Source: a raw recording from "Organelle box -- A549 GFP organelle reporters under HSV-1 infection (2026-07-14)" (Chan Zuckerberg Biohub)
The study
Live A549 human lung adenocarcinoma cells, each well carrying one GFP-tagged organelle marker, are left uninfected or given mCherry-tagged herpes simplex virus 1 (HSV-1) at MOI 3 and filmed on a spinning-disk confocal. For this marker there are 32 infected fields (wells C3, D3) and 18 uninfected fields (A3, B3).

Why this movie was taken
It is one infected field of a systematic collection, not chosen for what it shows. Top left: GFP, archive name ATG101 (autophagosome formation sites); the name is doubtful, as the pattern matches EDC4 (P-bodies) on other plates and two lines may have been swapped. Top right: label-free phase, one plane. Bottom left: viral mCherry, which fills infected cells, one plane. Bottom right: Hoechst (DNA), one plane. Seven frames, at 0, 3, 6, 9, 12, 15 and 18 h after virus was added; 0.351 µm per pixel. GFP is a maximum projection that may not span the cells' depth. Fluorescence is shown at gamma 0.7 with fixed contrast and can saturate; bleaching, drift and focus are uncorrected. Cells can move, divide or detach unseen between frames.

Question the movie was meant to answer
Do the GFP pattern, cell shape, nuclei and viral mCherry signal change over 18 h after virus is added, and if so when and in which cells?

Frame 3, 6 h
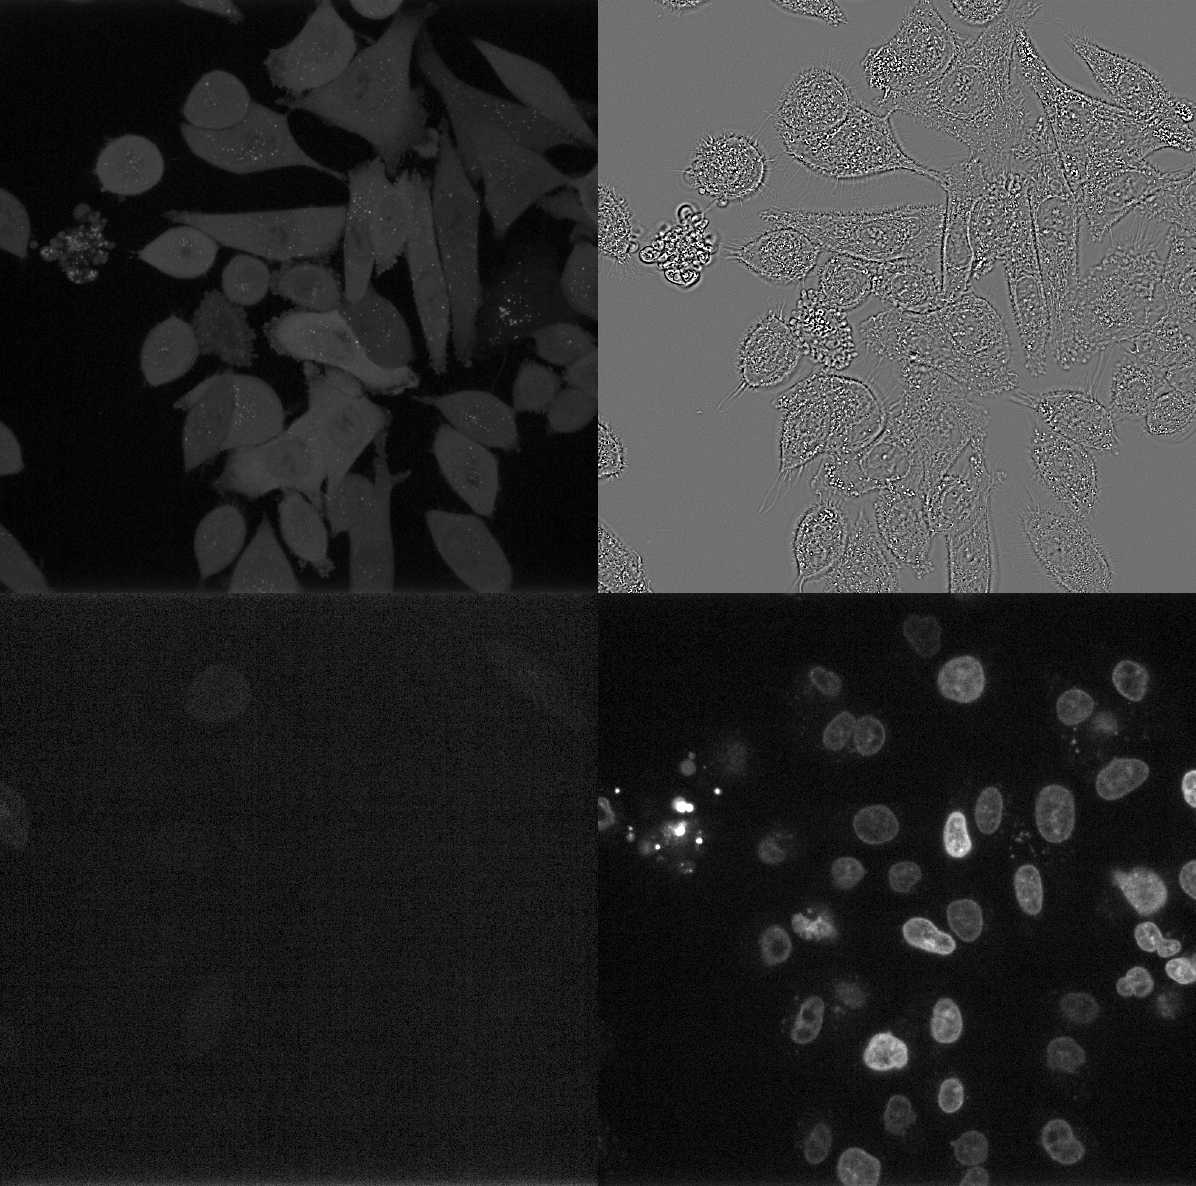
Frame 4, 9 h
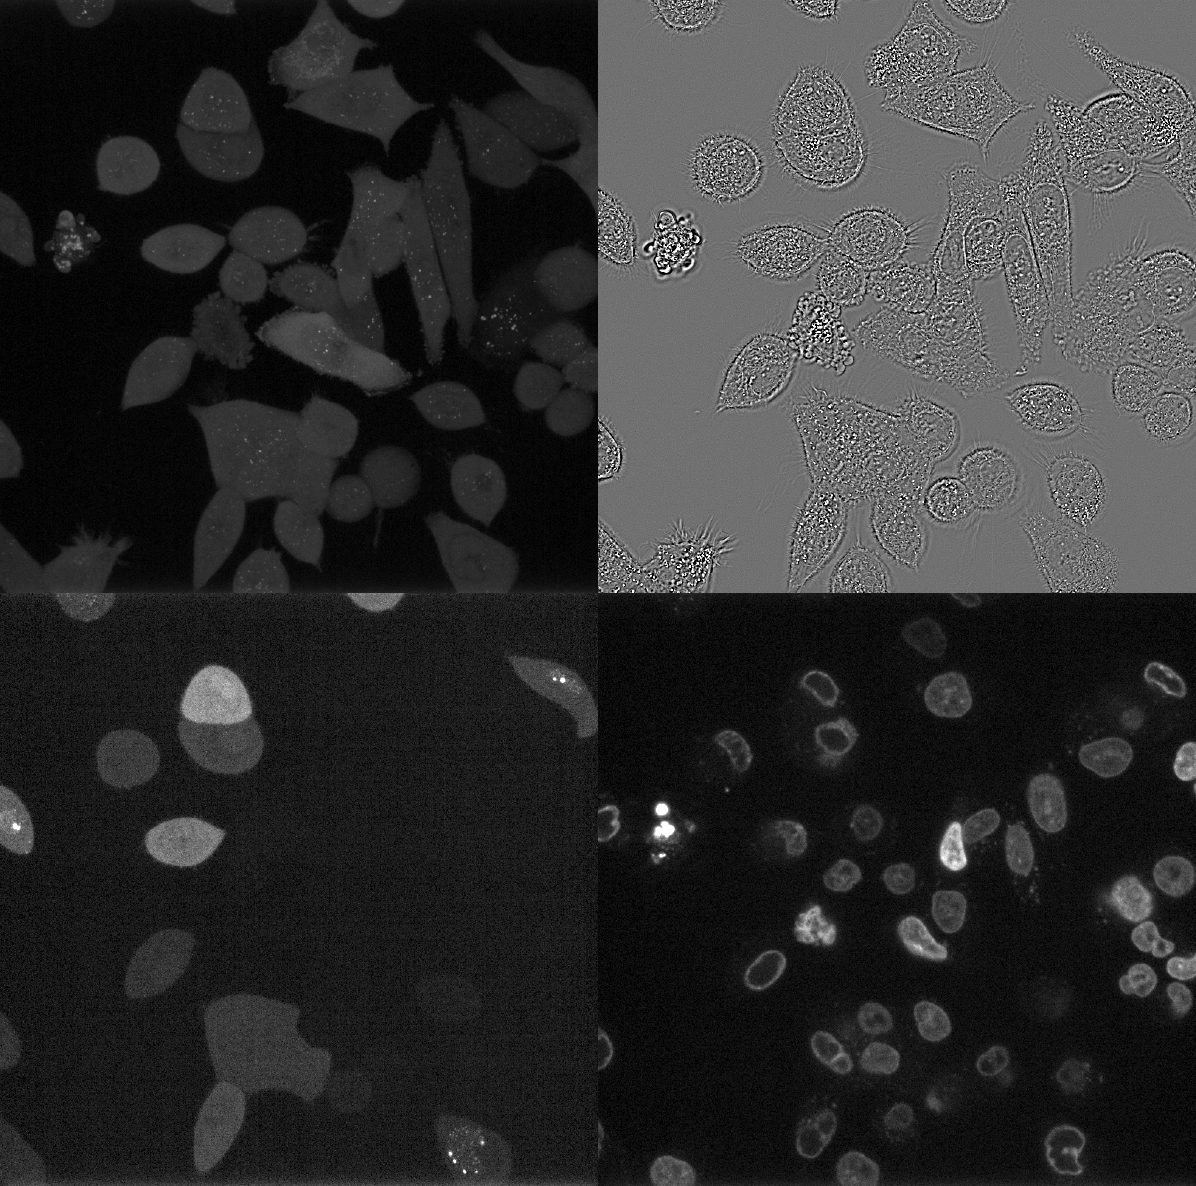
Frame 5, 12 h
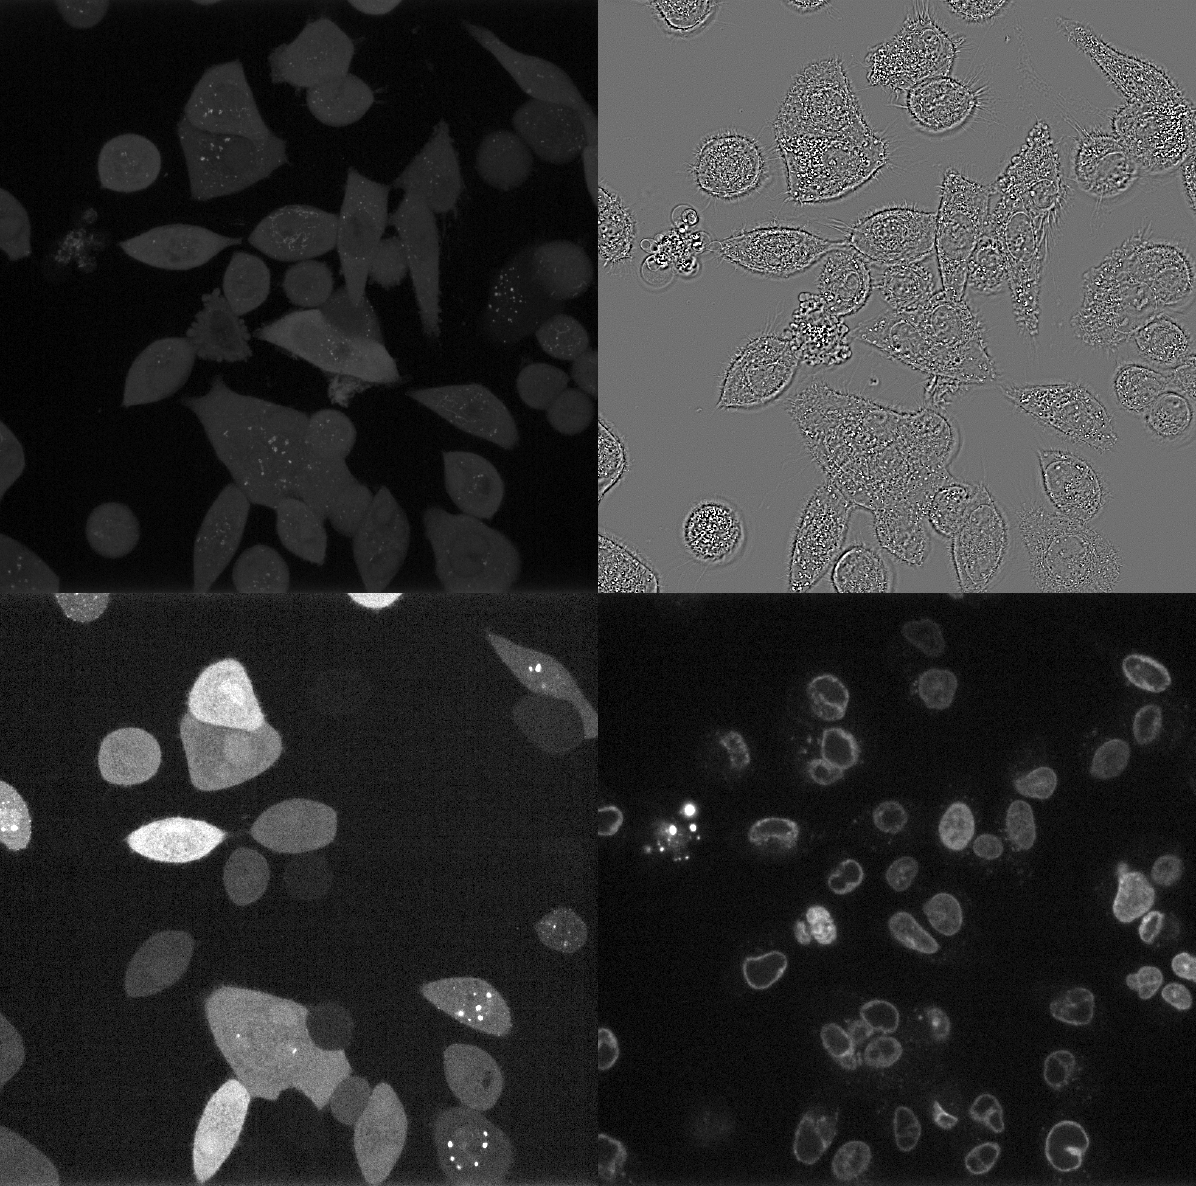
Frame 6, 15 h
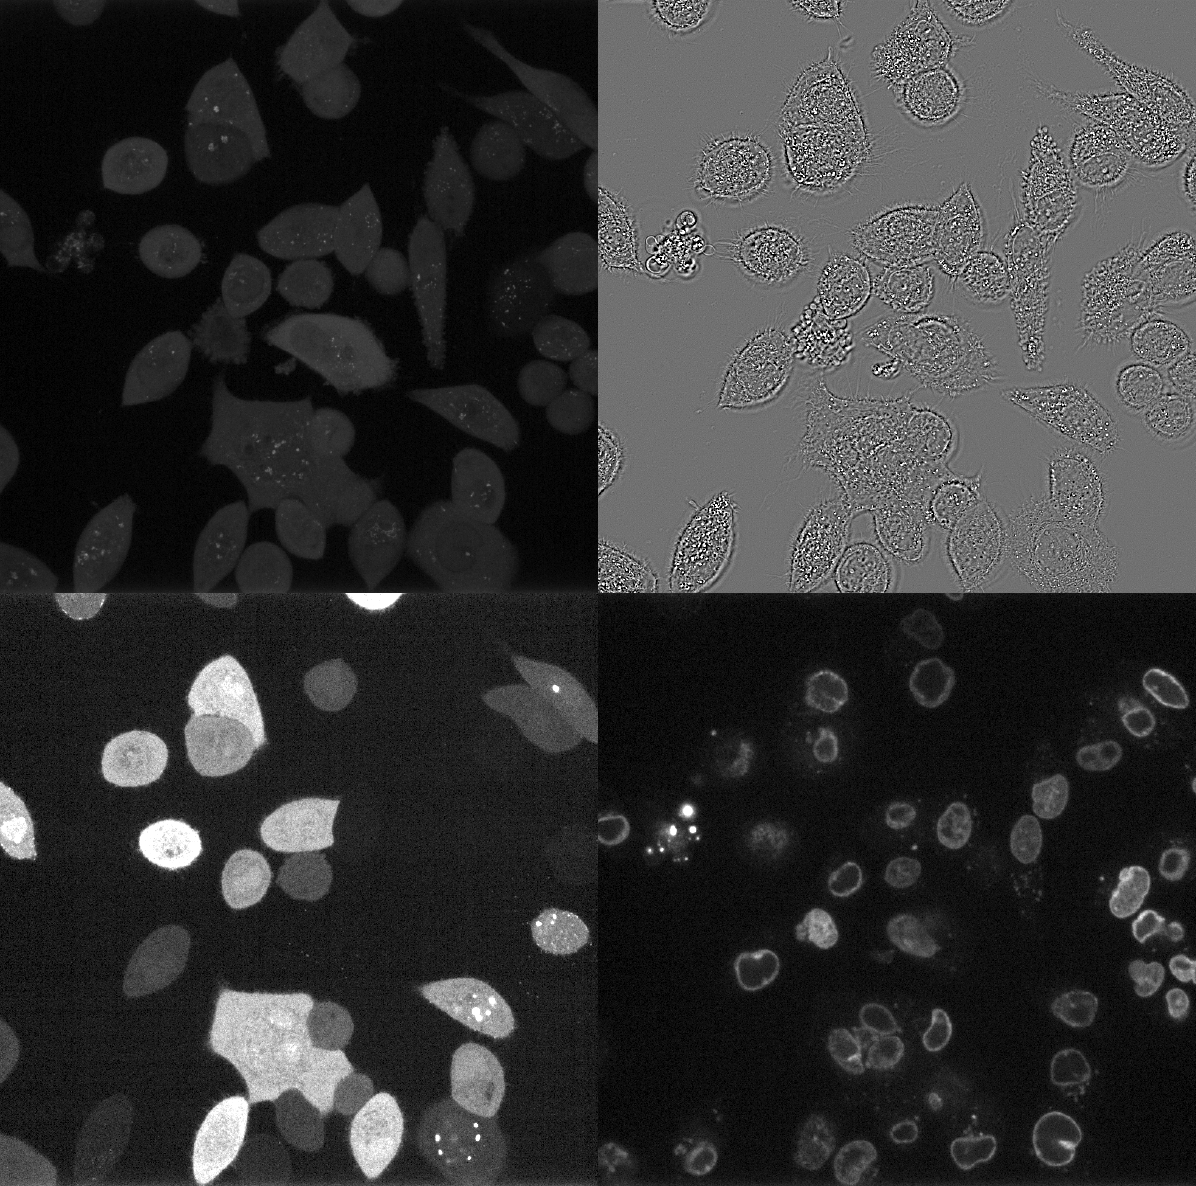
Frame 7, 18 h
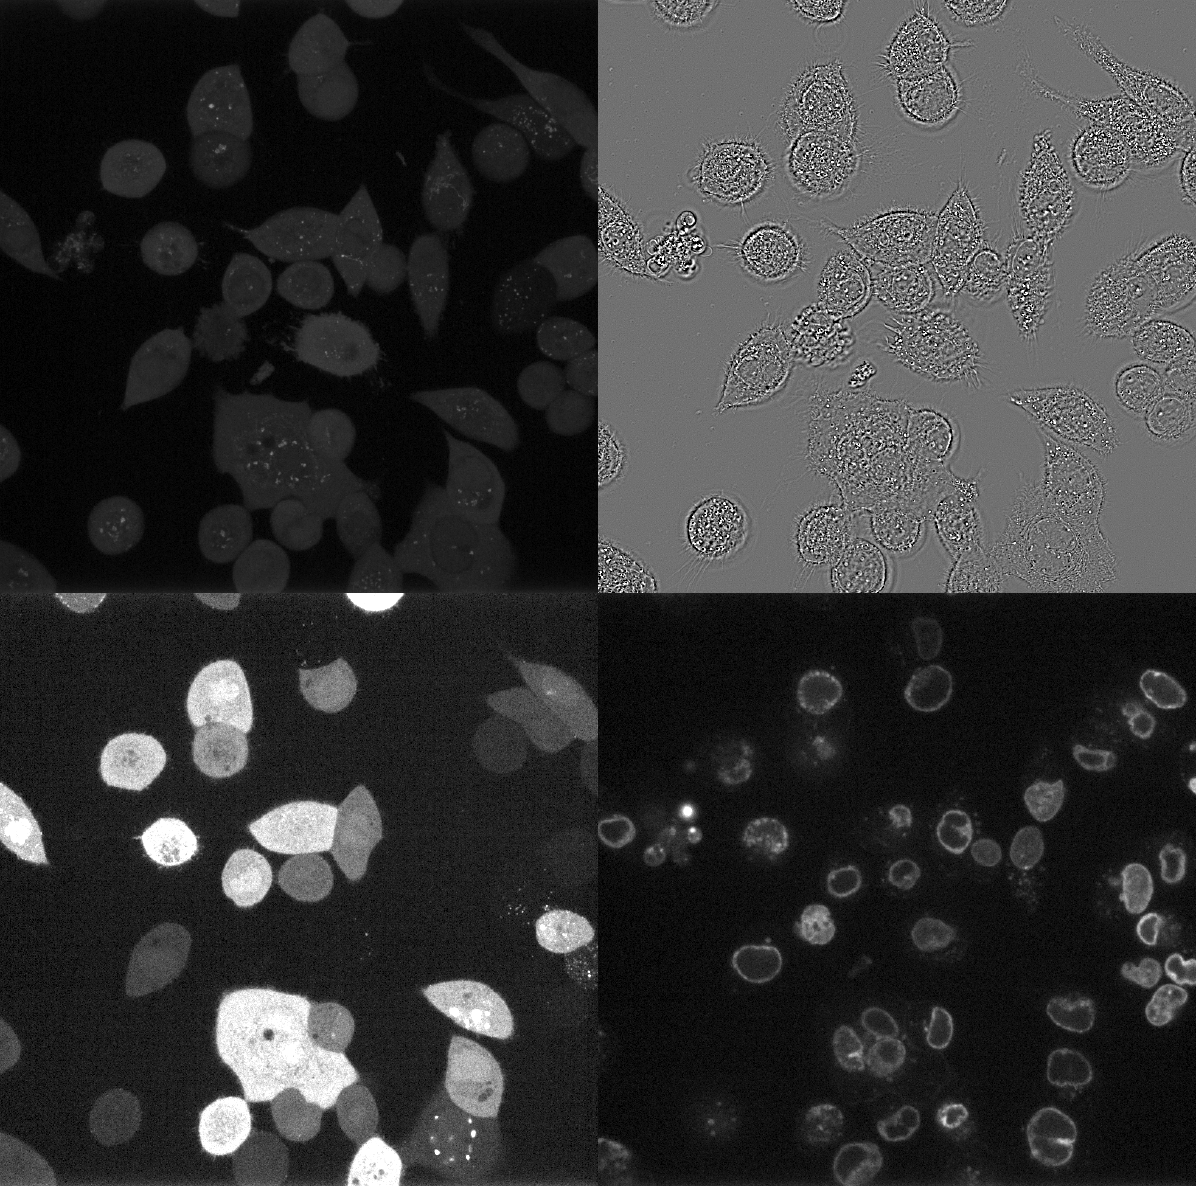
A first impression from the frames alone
GFP marker reorganises from puncta into branching threads in some cells, around or before reporter onset. Frames and earlier notes: the marker forms fine branching or perinuclear threads in several cells from 9 h. Some cells are still mCherry-negative and others have just turned positive, while the brightest cells keep round puncta. The notes record threads in another infected well but none in three uninfected fields. Established knowledge: P-bodies and autophagosome initiation sites are normally round or small, so threads are unexpected for either proposed identity. Inference: threads may be a transient early-infection state, such as recruitment to ER, mitochondria or cytoskeleton, that is lost later. Bleed-through of another structure or autofluorescent mitochondria, made visible as diffuse GFP falls, could also explain them.

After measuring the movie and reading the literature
Tagged-protein dots become threads in some virus-treated cells
In all four herpes-treated fields examined, a GFP-tagged protein that normally sits in round dots appears as fine branching threads in a minority of cells (12 of 300 blind-scored patches, against 0 of 150 from two uninfected fields), but whether infection itself causes this, and what the threads are, is untested.

Tests this claim still needs come first. Raw z-stacks, parental non-GFP cells, co-stains, genotyping and uninfected cells matched for sparseness were not available, and the one timing test fell short of significance (p = 0.07). What follows is a confirmed appearance with an untested cause.

The tagged protein is normally diffuse with round dots, as at 0 h and in the uninfected wells. From 9 h some cells in the virus-treated field show fine branched threads around the nucleus. The central cell has dots at 9 h, a network at 12 h when mCherry first appears, and dots again at 15 h. The upper cell shows threads only at 9 h and never turns mCherry-positive. In these two cells the bright area rose six- to ninefold and fell back; in one plainly threaded D_3_8 cell the same measure fell, so it is not a general detector.

All three other infected movies contain cases. In shuffled crops, 13 definite threads among 178 elongated objects were all from infected fields. Of 450 nucleus-centred patches, 12 of 300 infected and 0 of 150 uninfected had definite threads; 21 and 2 with doubtful ones. Eight of the 12 come from one field and at least two are the same cell. Blinding was imperfect, and the unit that matters is the field (4 against 2). A plain automatic count did not separate the conditions.

Timing: threads were in 3/135 reporter-negative, 8/120 intermediate and 1/45 bright patches. In 18 cells chosen by eye, 8 began in the onset frame, 2 then or one frame after, 4 later, 1 before, and 3 had no reporter. Two kept threads over 6-9 h.

I favour infection-linked redistribution onto a perinuclear network, at about even odds. Several thread nuclei have the ring-like DNA of productive infection, but two reporter-negative ones do not, and the treated cultures are sparse and contracted while controls are confluent, so general stress is the main rival. The maximum projection could turn moving dots into trails; branched nets beside sharp dots argue against it but only raw stacks can exclude it. Unmasked autofluorescence fits poorly, since cytoplasmic GFP barely changes as threads appear, but lacks its control. The marker's name is doubtful.

No paper comes with the record, and I opened none. From search openings the nearest is P-body contact with ER (PMC10088059); no thread report in HSV-1 was found. Next: blind scoring of all 50 fields, raw stacks, parental cells, sparse controls, and DCP1A, ATG13, ER and mitochondrial stains.

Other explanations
1. Stress, rounding or sparse culture in the treated wells, not requiring viral expression in that cell (about 25%). For: 3 of 18 followed thread cells had no reporter; infected fields are sparse and contracted, controls confluent. Against: threads look commoner at intermediate mCherry (8/120 against 4/180), but p = 0.07. No matched control.
2. Moving puncta smeared by the z-stack maximum projection (about 10%). For: some threads are beaded. Against: continuous branched nets, while neighbours in the same frame have sharp dots. Only raw stacks can exclude it.
3. Autofluorescent mitochondria or another structure unmasked as diffuse GFP falls (about 10%). For: mitochondrion-like look of the upper cell and D_3_8 b; no parental line. Against: cytoplasmic GFP hardly changes as threads appear (upper cell 115, 124, 95; central 100, 87, 73) and threads vanish as it falls further.
4. Chance rows of dots (about 4%): explains many automatic hits, not the branched nets.
5. mCherry bleed-through (about 1%): threads occur in mCherry-negative cells and are not visible in mCherry.

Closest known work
No paper was opened; the only source read was the dataset record. All below are judged from title and opening in the search output, so novelty is provisional.
Nearest: PMC10088059 (not opened; ER contact sites regulate dynamics of membraneless organelles): same, a P-body link to the ER and to fusion and fission; differs, no virus and no threads in the part seen.
PMC9327678 (not opened; vhs-GFP HSV-1): same, a juxtanuclear pattern when first expressed; differs, a viral protein in clusters.
PMC13544240, PMC12637519 (not opened; ULK1 complex recruitment to membranes): same, a route for ATG101 onto membrane; differs, reconstitution, no HSV-1.
PMC10152145 (not opened; Arabidopsis P-body networks that interface with membranes): plant, no virus.
PMC7370233 (not opened; XRN1-DCP1/2 aggregation): RNA viruses.
Searches on P-bodies in HSV-1 or herpesviruses, ATG101/ULK1 in HSV-1 (27, 37) and elongated P-bodies (28) showed no report of threads. Left as possibly new: the thread form of this marker in HSV-1-treated cells.

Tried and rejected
Automatic skeleton-length counts on all six movies: failed to separate conditions; high at 0 h and in controls because of cell edges, lamellipodia and rows of puncta, and inflated in D_3_11 by one saturated cell. Bright-pixel fraction: fell in one plainly threaded cell, so not a reliable detector. Pixel correlation with other channels: no strong match, weak test. Repeated frames, drift and saturation: rejected as causes. 'Always before reporter onset': rejected, 1 of 18 clearly before, 3 with no reporter. 'Always lost later': rejected (D_3_11 c, d). Significant clustering at intermediate mCherry: not established (p = 0.07). A check was refused at the search limit.

